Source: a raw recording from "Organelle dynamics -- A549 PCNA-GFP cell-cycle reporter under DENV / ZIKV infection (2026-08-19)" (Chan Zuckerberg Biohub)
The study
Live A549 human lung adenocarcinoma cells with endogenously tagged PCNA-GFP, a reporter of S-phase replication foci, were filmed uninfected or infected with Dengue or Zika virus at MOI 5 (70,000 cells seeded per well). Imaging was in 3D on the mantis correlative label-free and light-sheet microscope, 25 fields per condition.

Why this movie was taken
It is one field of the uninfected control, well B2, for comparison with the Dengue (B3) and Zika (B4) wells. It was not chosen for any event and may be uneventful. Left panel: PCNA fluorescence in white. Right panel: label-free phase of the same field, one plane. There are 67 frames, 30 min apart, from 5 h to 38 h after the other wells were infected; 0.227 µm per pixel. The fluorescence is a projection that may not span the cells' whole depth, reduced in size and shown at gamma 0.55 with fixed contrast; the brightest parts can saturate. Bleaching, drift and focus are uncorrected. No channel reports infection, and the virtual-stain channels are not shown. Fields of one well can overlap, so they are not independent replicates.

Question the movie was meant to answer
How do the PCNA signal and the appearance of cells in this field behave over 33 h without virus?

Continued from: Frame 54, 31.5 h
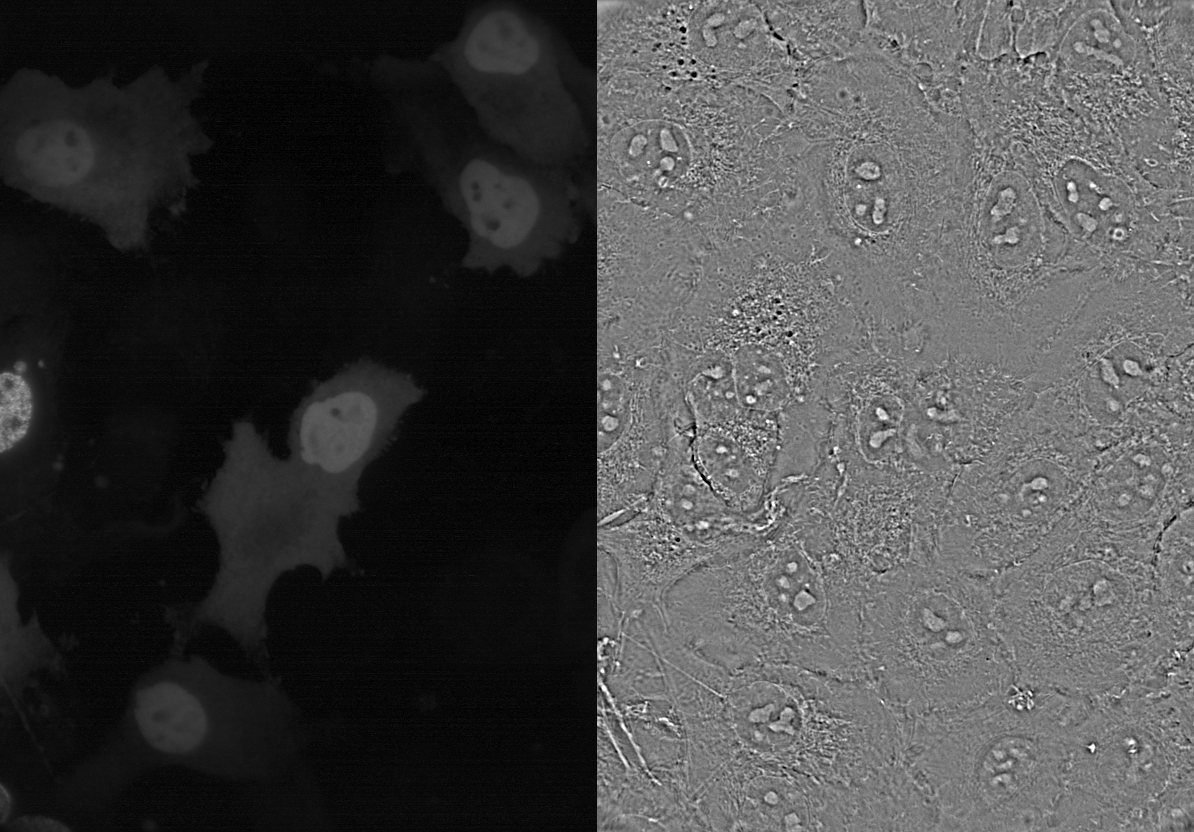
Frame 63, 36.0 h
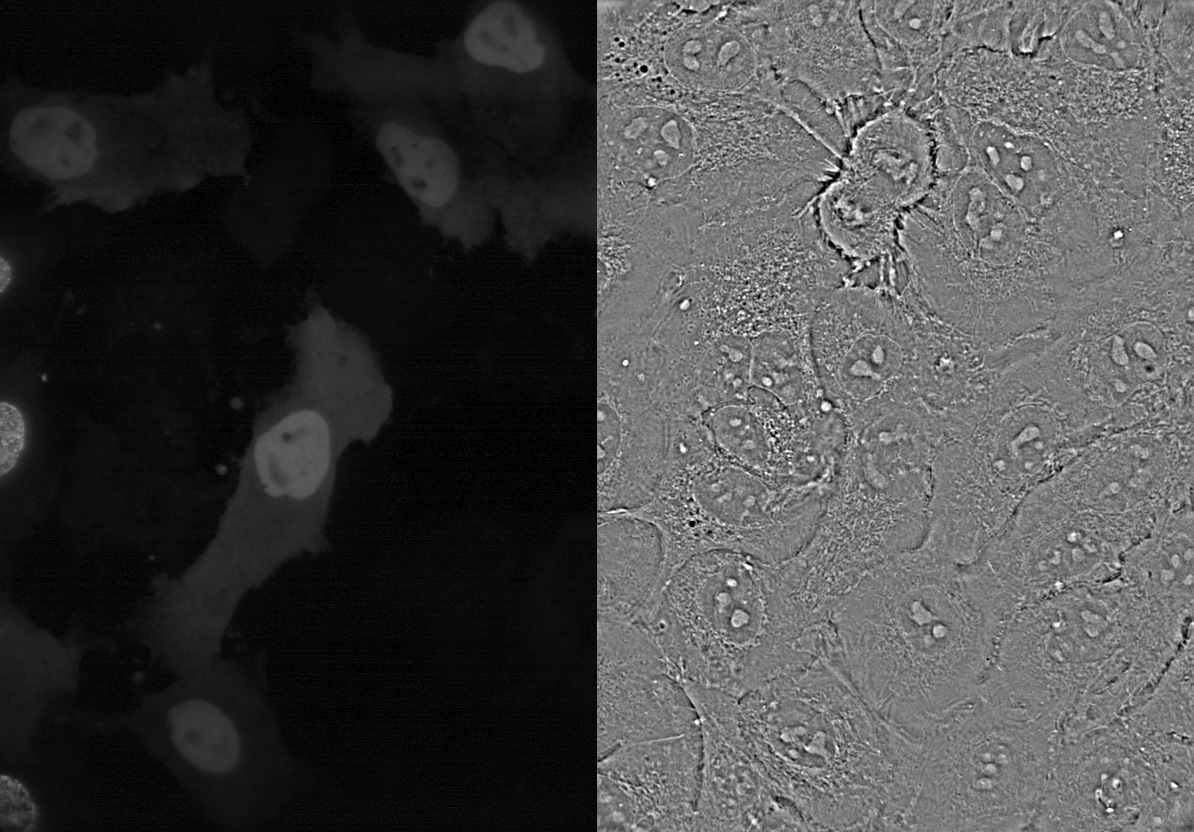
The layer keeps proliferating. An unlabelled upper-central cell enters mitosis: its nucleoli break up by 35.0 h, and by 36.0 h two round lobes hang on retraction fibres, so it is in or just past cytokinesis. At the lower right, another unlabelled cell is contracted and fringed with fibres at 33.0 h. Two neighbouring nuclei occupy its place by 34.0 h, so it probably divided.

The left-edge cell is still in S phase about 6 h after entry, but its PCNA foci become finer and denser. This supports the earlier caution that coarse foci did not mean late S, although focus may contribute. The round body beside its nucleus keeps its own PCNA speckles from 32.0 h until it passes out of view by about 35.5 h, which strengthens the reading of a replicating micronucleus. The small specks scattered elsewhere change from frame to frame and are probably unrelated fragments. Two more replicating nuclei enter at the left edge.

The other labelled nuclei stay diffuse. The central cell migrates without starting replication: it spreads a broad upper protrusion, extends then withdraws a side process, and stretches back to its lower neighbour by 36.0 h, reversing its earlier retraction.

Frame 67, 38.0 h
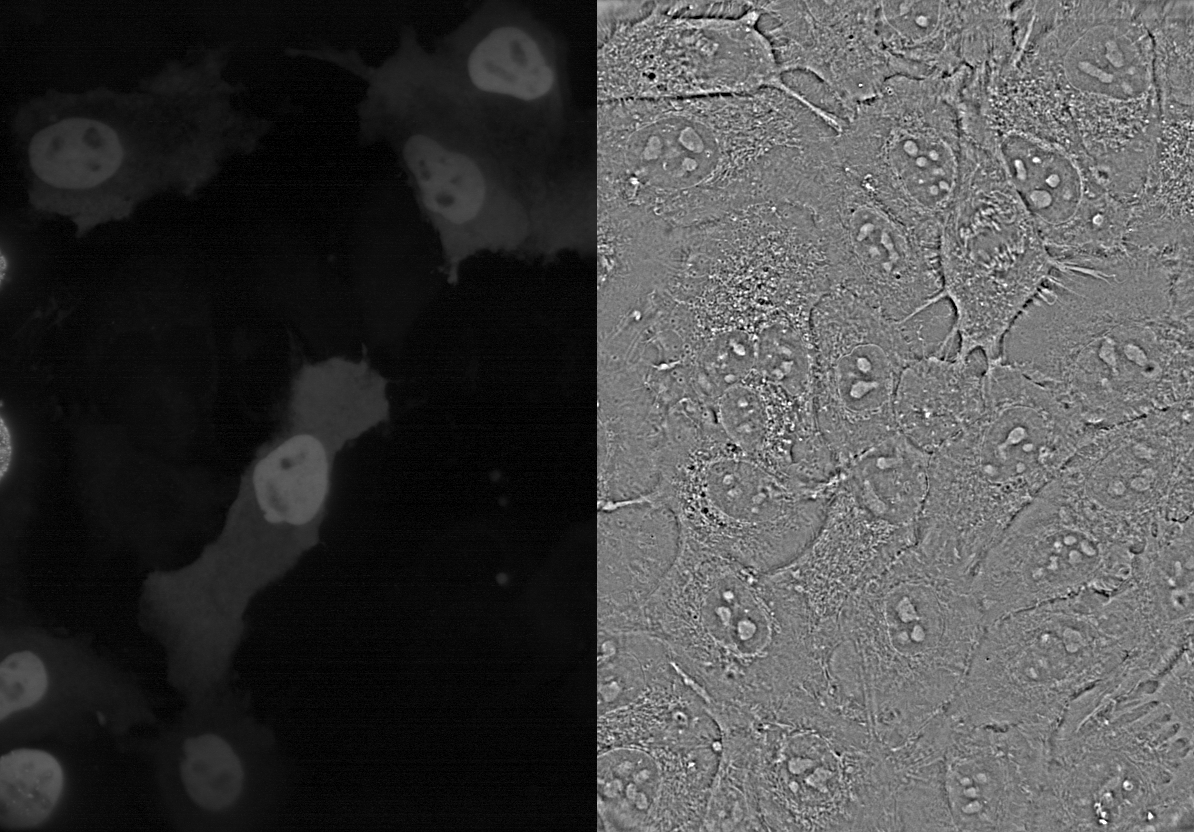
A bottom-left nucleus finishes S phase here. Its PCNA foci coarsen from fine at 36.0 h to large, separate clusters by 37.5 h, then are replaced by near-uniform PCNA around dark nucleoli at 38.0 h. This late-S pattern followed by dispersal within about 30 min again fits clamp unloading as the last heterochromatin is copied, so this cell is probably in G2. The left-edge cell still has fine foci about 8 h after entry, so it has not finished.

The unlabelled pair respreads by 36.5 h and has clear nucleoli by 37.0 h, confirming division. The neighbouring unlabelled cell loses distinct nucleoli by 37.5 h and contracts onto retraction fibres by 38.0 h, probably in early mitosis. A cell at the top left also contracts, but its stage is unclear.

The remaining labelled cells stay diffuse. The central one shortens its upper protrusion without starting replication. Without virus, cells are still cycling at 38 h, with marked cell-to-cell variation in timing.

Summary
These A549 cells cycle asynchronously, and PCNA reports each labelled cell's replication state. Clamps load into foci at S entry (bottom-central cell by 5.5 h; others by 14.5, 25.5 and 30.0 h). The foci usually become large, separate clusters as late-replicating heterochromatin is copied (both upper cells at 17.0 h), then PCNA becomes diffuse within about 0.5 to 1 h, probably by clamp unloading. It stays nuclear through G2 and fills the cell once the envelope breaks down (11.0, 18.0, 22.0 and 25.5 h). Daughters begin to re-import it within about an hour, with nuclear contrast rising over several more hours, and show no foci in early G1.

Timing varied widely. The bottom-central cell spent about 17 h in S, the upper cells at least 12 h, and G2 lasted about 3 to 8 h. The lower-central cell's left daughter, born about 12.0 h, entered S at 25.5 h, a G1 of about 13.5 h, while her sister was still diffuse at 28.5 h. The lower-left cell's visible daughter was still diffuse at 38.0 h, over 19 h after birth. Unlabelled cells also divided repeatedly, seen by rounding and nucleolar loss. Cells migrated throughout, including during S phase. Division left the layer more crowded by 38.0 h, yet still cycling, with one cell leaving S and another probably entering mitosis.

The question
Without virus, PCNA keeps switching between diffuse, focal and mitotic states, and cells spread, round, divide and respread. I saw no clear death and no spreading cytopathic change. The movie answers this clearly for the labelled cells that stayed in view, but only partly for the whole field. Frames at 5.0, 10.5, 17.0 and 26.0 h show the replication patterns, G2, late S, and mitosis beside new S entry; 38.0 h shows a crowded, living layer.

Many cells had no detectable PCNA and others left view, so S-phase fractions would be biased. Bleaching and focus limit intensity comparisons. One field cannot show what the viruses change.

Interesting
1. G2 length ranged about twofold: 3 to 4 h in the lower-central and central upper cells, 7 to 8.5 h in the lower-left and upper-left cells. The lower-left cell kept PCNA points, so unfinished replication or repair may have delayed it. The difference is well supported, the cause uncertain, and four cells cannot establish two groups. Imaging 53BP1 with PCNA, with and without ATR or WEE1 inhibition, would test it.

2. S phase was long, about 17 h in one cell, and G1 was uneven, even between sisters. Replication stress, illumination or the tag could slow forks or origin firing. Other A549 cells with tagged PCNA can enter a prolonged, p21-dependent G0/G1-like state (PMC11876327), which could explain the daughters that stayed diffuse. I am confident of the lengths, not the causes. Untagged and unilluminated cells given EdU pulses, plus p21 or CDK2-activity reporters, would separate these.

3. A small round body beside the left-edge nucleus was smooth through 31.0 h and gained its own PCNA foci at 31.5 h, about 1.5 to 2 h after its nucleus. It is probably a micronucleus replicating late. Confidence is moderate, since DNA is not labelled and only one was followed into S. A DNA or lamin marker with EdU would decide.

